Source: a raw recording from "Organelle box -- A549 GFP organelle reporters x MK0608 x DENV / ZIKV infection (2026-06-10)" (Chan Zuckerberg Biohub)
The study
Live A549 human lung adenocarcinoma cells carry one GFP organelle marker and one mCherry virus reporter. Wells combine MK-0608, an inhibitor of viral genome replication, or its solvent DMSO with infection or no infection, and are imaged in 3D every 6 h on a spinning-disk confocal.

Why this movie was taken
It is one of 16 fields of Zika virus plus 30 uM MK-0608 (well D5), in a set with uninfected and DMSO wells. It was not chosen for what it shows; fields of one well may overlap and are not independent. Top left: GFP-TOMM20 (mitochondrial outer membrane), maximum projection that may not span the cells' depth. Top right: label-free phase, one plane. Bottom left: mCherry pAL17, a ZIKV translocation sensor; from general knowledge, such sensors sit in the endoplasmic reticulum and enter the nucleus once cut by the viral protease. Bottom right: merge, GFP green, mCherry magenta. Four frames, at 0, 6, 12 and 18 h after the first; filming began a few hours after virus was added, dose not given. 0.352 µm per pixel. Gamma 0.7, fixed contrast, bright parts can saturate; no bleaching, drift or focus correction. Cells can move, divide or detach unseen between frames.

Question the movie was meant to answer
With virus and drug both present, do sensor location, mitochondria or cells change over 18 h, and if so how?

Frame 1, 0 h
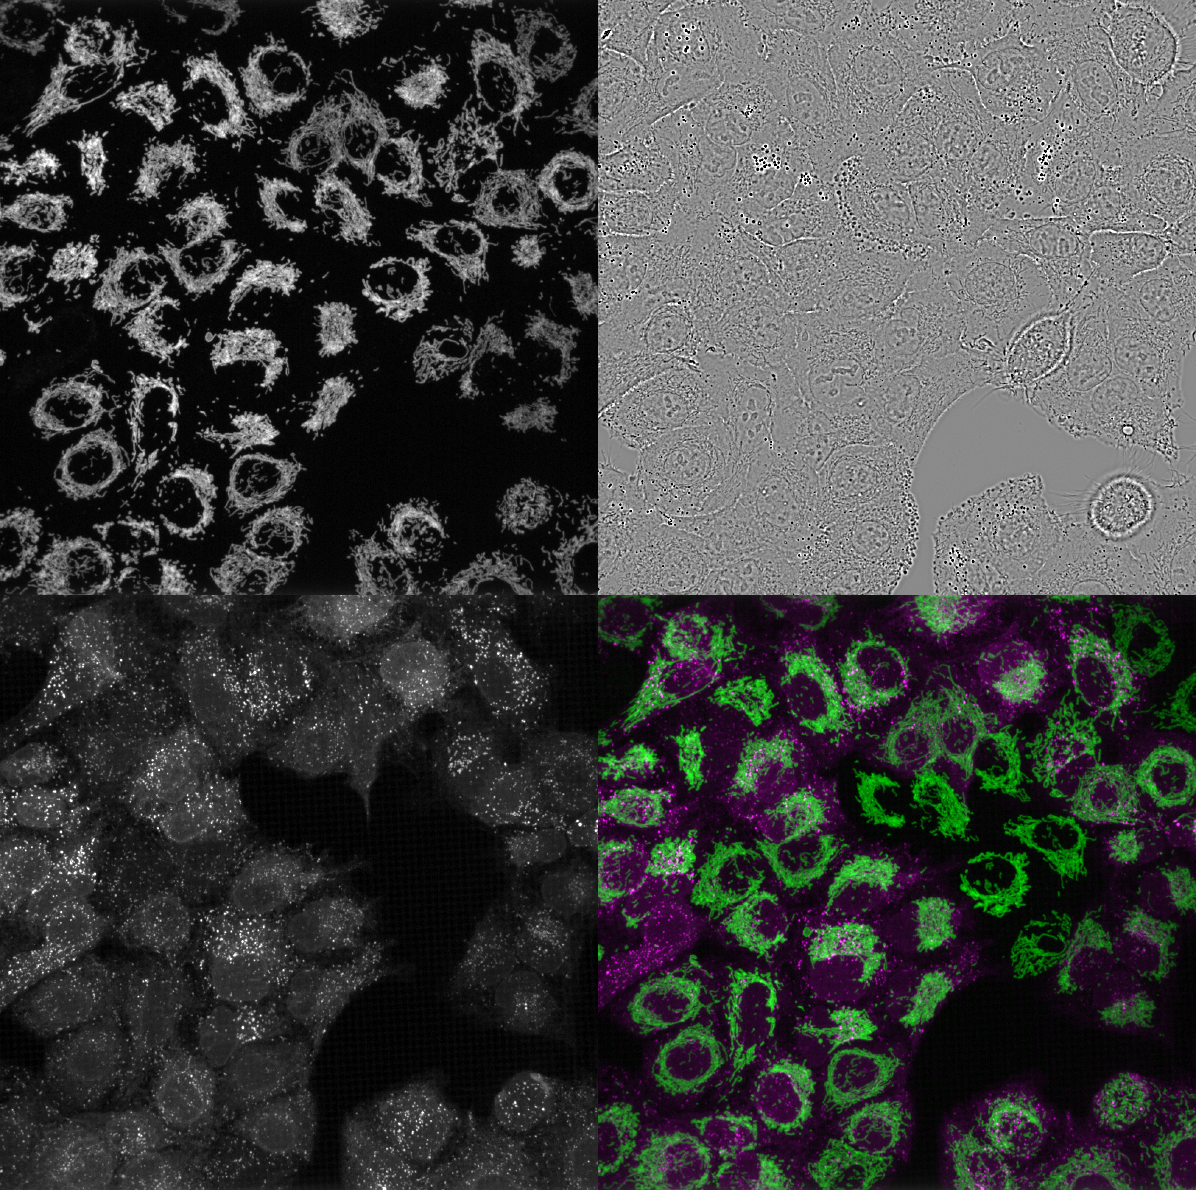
These A549 lung epithelial cells form a nearly closed sheet in which two processes can be followed: viral protease activity and mitochondrial organisation. Zika's RNA genome is normally translated at the ER, where the NS2B-NS3 protease cuts the viral polyprotein and new genomes are copied. A sensor anchored in the ER and cut by that protease should release mCherry into the nucleus. MK-0608, a nucleoside analogue, is known to block the viral polymerase; entry and translation of the incoming genome should remain possible, but without amplification little protease should accumulate.

At this first time point the cells look healthy and well spread. TOMM20 outlines abundant, mostly tubular mitochondria, ringed around nuclei in some cells and gathered to one side in others, with no widespread fragmentation. pAL17 shows a diffuse cell-body signal plus bright puncta, which are possibly lysosomes holding undegraded mCherry or sensor aggregates. Some nuclei already carry a weak, smooth signal, but projection overlaps cytoplasm above and below them, so this is a baseline rather than evidence of cleavage. A group of cells beside the gap has mitochondria but almost no sensor, so they cannot report infection. One rounded cell held by fine retraction fibres is probably entering or in mitosis, though rounding before detachment is possible.

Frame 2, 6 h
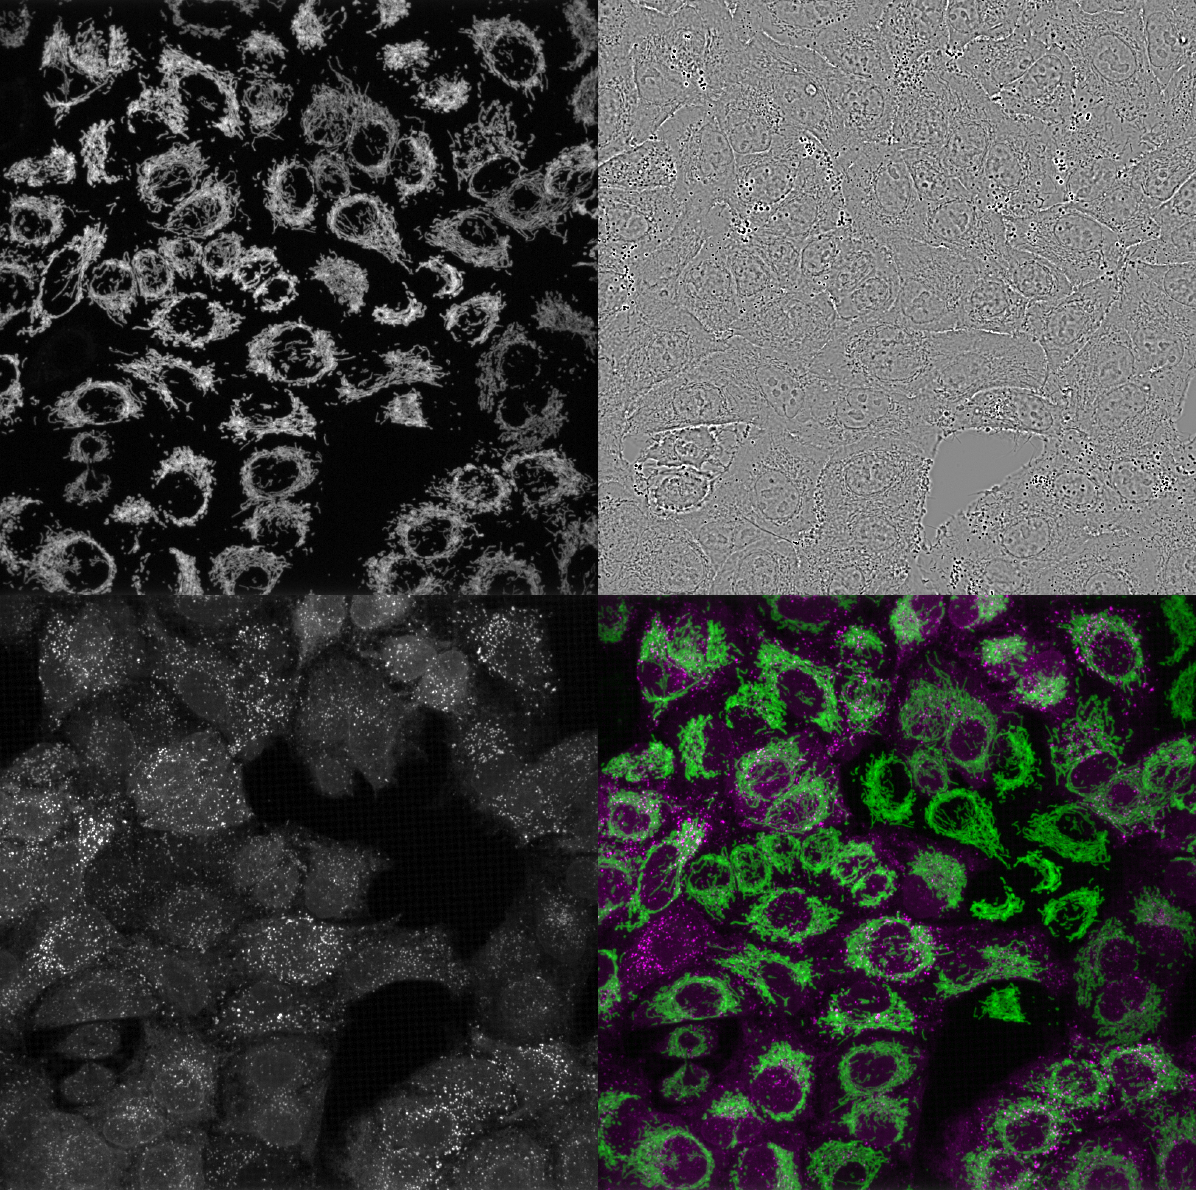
The cells spend this interval growing and dividing, with no sign of viral protease activity. Neighbours spread into the gap, leaving a small triangle of bare substrate. Small, closely paired cells have appeared, several with facing mitochondrial rings or crescents, as expected of recent daughters. One weakly sensor-positive pair is probably finishing cytokinesis: its two mitochondrial masses are still joined by a thin TOMM20 strand. The rounded cell seen earlier is gone and flat cells occupy its area. That fits completed mitosis, though its fate was not filmed.

Mitochondria remain tubular in most cells, so the new shapes probably reflect inheritance and respreading after division. pAL17 stays diffuse and punctate, with no nuclei clearly brightening above their cytoplasm; the smooth signal in some compact cells could simply come from their thickness. Low protease under MK-0608 would explain this, but so would too few infected cells or too little time. The sensor-negative group persists and remains uninformative.

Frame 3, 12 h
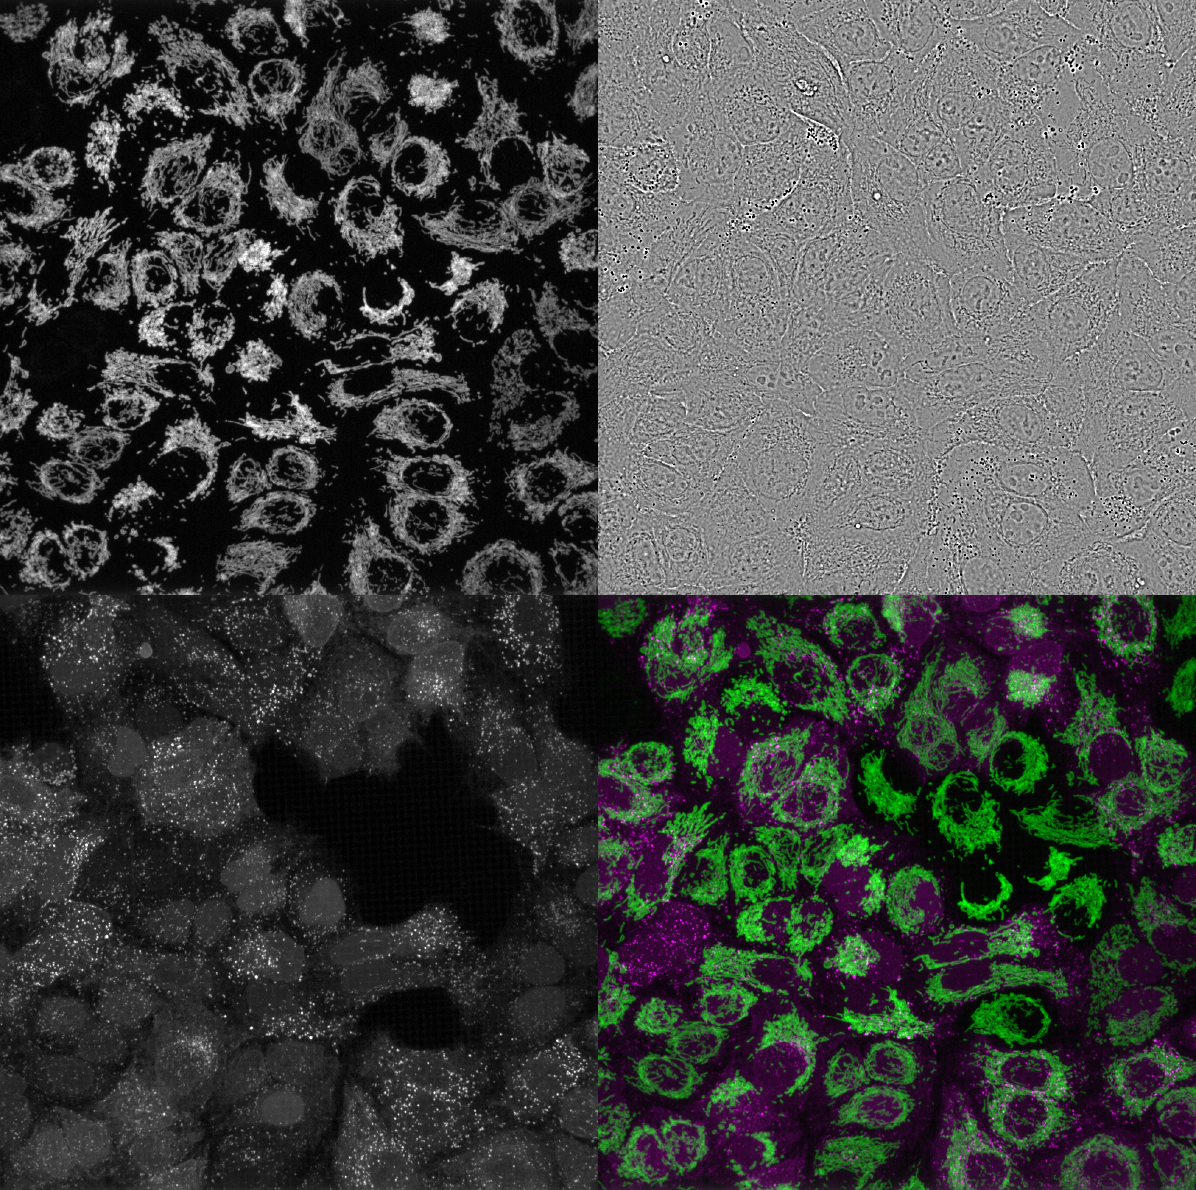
The first plausible sign of viral protease activity appears now, in a minority of cells. Below the sensor-negative group, in the lower part of the sheet and in one cell toward the upper left, pAL17 forms smooth ovals; the five clearest are about 1.7 to 2.9 times brighter than the cytoplasm around them. Several sit inside a TOMM20 ring or beside a crescent, as nuclei would. Cleaved mCherry entering nuclei would explain this. Three uninfected fields, with or without drug, never show nuclei of this brightness, which argues against cell thickness or spontaneous cleavage as the main cause. One infected DMSO field already has nine such nuclei at 6 h and about 37 at 12 h, so here MK-0608 probably delays protease build-up. What remains may come from incoming genomes that are still translated, or from some replication that escapes.

Mitochondria remain largely tubular. Just below the sensor-negative group, small neighbouring cells that had rings at 6 h are replaced by cells with dense clumps, some with shorter pieces. A sensor-negative cell forms a tight crescent too, and uninfected fields contain clumps and crescents, so this shape cannot be tied to protease activity.

The sheet stays viable: cells have spread over the last bare substrate, and the earlier pair now has separate, fuller mitochondrial rings with no connecting strand, consistent with completed cytokinesis.

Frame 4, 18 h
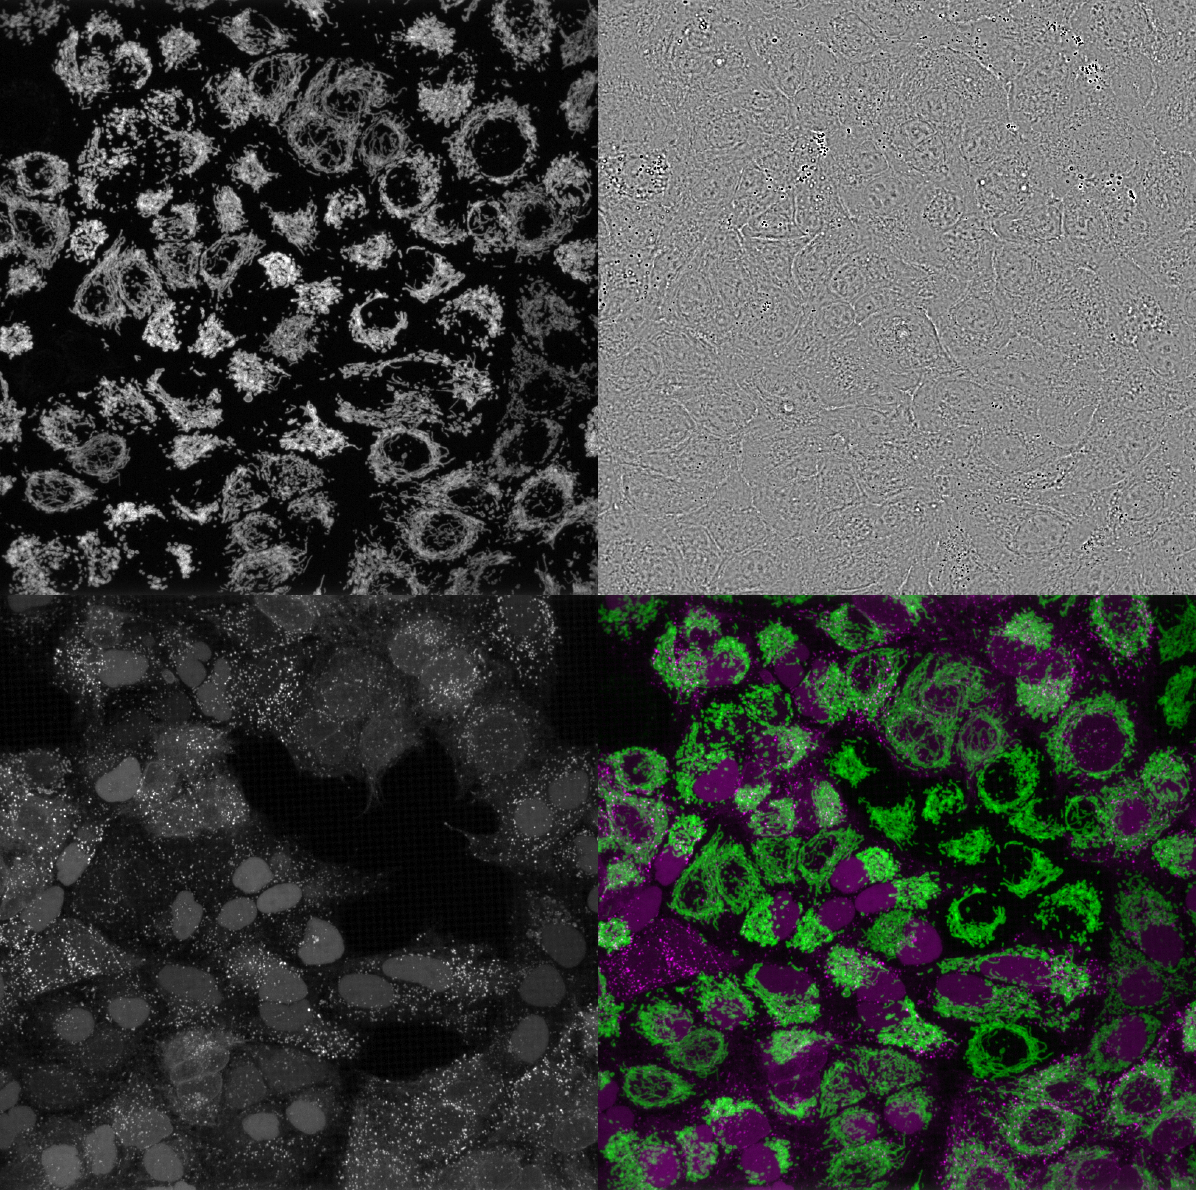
Viral protease activity now looks widespread, which strengthens the tentative 12 h reading. At least 27 cells across the sheet have smooth, sharp-edged, sensor-filled nuclei, typically about three times brighter than their surroundings, as expected if NS2B-NS3 frees mCherry from the ER. Three uninfected fields show at most two dim candidates each, so this accumulation goes with the virus. An infected DMSO field had about 37 such nuclei six hours earlier, and its brightest are nearly twice as bright, so 30 µM MK-0608 probably delays and weakens the infection without stopping it. Some genome replication escaping the drug is likely, since 11 µM nearly abolished Zika antigen in Vero cells (PMC4862633); slow build-up of cleaved reporter from incoming genomes could contribute.

Mitochondria change modestly alongside: many cells with bright nuclei hold theirs in a clump or crescent beside the nucleus, often as shorter, less aligned pieces, while many cells without nuclear sensor keep tubular rings. Zika builds its replication compartment from ER beside the nucleus (PMC13517270), which could displace mitochondria; that is a guess here. Uninfected cells form the same one-sided clumps, and several sensor-negative cells here do too, so the shape alone is not a sign of infection. In the infected DMSO field fragmentation is clearer, which fits a milder infection under drug.

Toward the upper left some sensor-filled nuclei are indented or lobed, revealed by the mCherry inside them. The sheet remains attached, without widespread rounding or loss, so any infection has not yet become overtly cytopathic.

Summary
Zika's incoming genome is normally translated at the ER, where NS2B-NS3 protease matures the viral proteins that copy it. MK-0608 should block copying and so limit protease, while ER-anchored pAL17 should release mCherry into nuclei when cut. At 0 h the A549 cells are healthy, with tubular TOMM20 networks and diffuse, punctate sensor. By 6 h they have spread into the gap, and paired cells, one pair joined by a mitochondrial strand, point to recent division. The last bare substrate is covered by 12 h, when a minority of cells, about five clearly, have smooth sensor-bright nuclei. By 18 h at least 27 cells have sharply filled nuclei, and many of these hold their mitochondria in clumps or crescents to one side. Others, notably toward the lower right, keep punctate sensor and tubular rings. The sheet stays attached. Infected DMSO cells reach this state about 6 h sooner and more brightly, while uninfected cells do not reach it. The drug therefore probably delays and weakens infection but lets some through.

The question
Largely answered for the sensor, partly for mitochondria. Sensor location changes: there is no clear nuclear accumulation at 0 or 6 h, a little at 12 h and plenty, though not in all cells, at 18 h. Three uninfected fields, two with drug and one with DMSO, lack bright nuclei throughout, so the change goes with the virus. One infected DMSO field had about 9, 37 and 40 such nuclei at 6, 12 and 18 h, against 1, 5 and 27 here. A second field of the drug-treated well also turned late, with 15 at 18 h. Mitochondria change less: fragmentation rises slightly at 18 h, less than in infected DMSO cells, and clumps or crescents also occur in uninfected cells and here from 0 h. In other cell lines Zika fragments mitochondria by 48 h (PMC7381349), so a mild viral effect is plausible but unproven. Cells grow, divide and close the gap, without widespread rounding or loss. Each condition is one well with one or two fields compared, and sensor-negative cells cannot report. Replication itself was not measured; that needs a viral RNA or protein stain.

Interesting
1. Nuclear-sensor cells lie in groups at 18 h, including compact neighbours just below the sensor-negative patch, where small paired cells lay at 6 h. Daughters may share an infection or reporter level, or virus may spread locally. Moderately sure of grouping, unsure of cause. Test: film every 15–30 min, track lineages, and block new entry after inoculation with neutralising antibody.

2. Some sensor-negative cells also clump their mitochondria, one forming a tight crescent at 12 h and several compact masses by 18 h. These could be unreported infections, but uninfected cells with and without drug make similar shapes, so crowding or ordinary variation is enough to explain them. Sure of the shapes, unsure of the cause. Test: stain for viral NS3 or double-stranded RNA and score fragment length rather than position.

3. Near the upper left at 18 h, some sensor-filled nuclei are indented or lobed, with small bodies nearby. More strongly lobed, petal-like nuclei occur in another field of this well and in infected DMSO cells. An uninfected, drug-treated cell also has a lobed nucleus, so virus is not required, and filling by mCherry makes lobes easier to see. Faulty mitosis, or pressure from remodelled ER, could shape them. Zika does disturb centrosomes and spindle positioning in other cells (PMC5303270). Moderately sure of lobing, unsure of cause. Test: examine the z-stack, stain DNA and lamin, and count lobed nuclei in every condition.

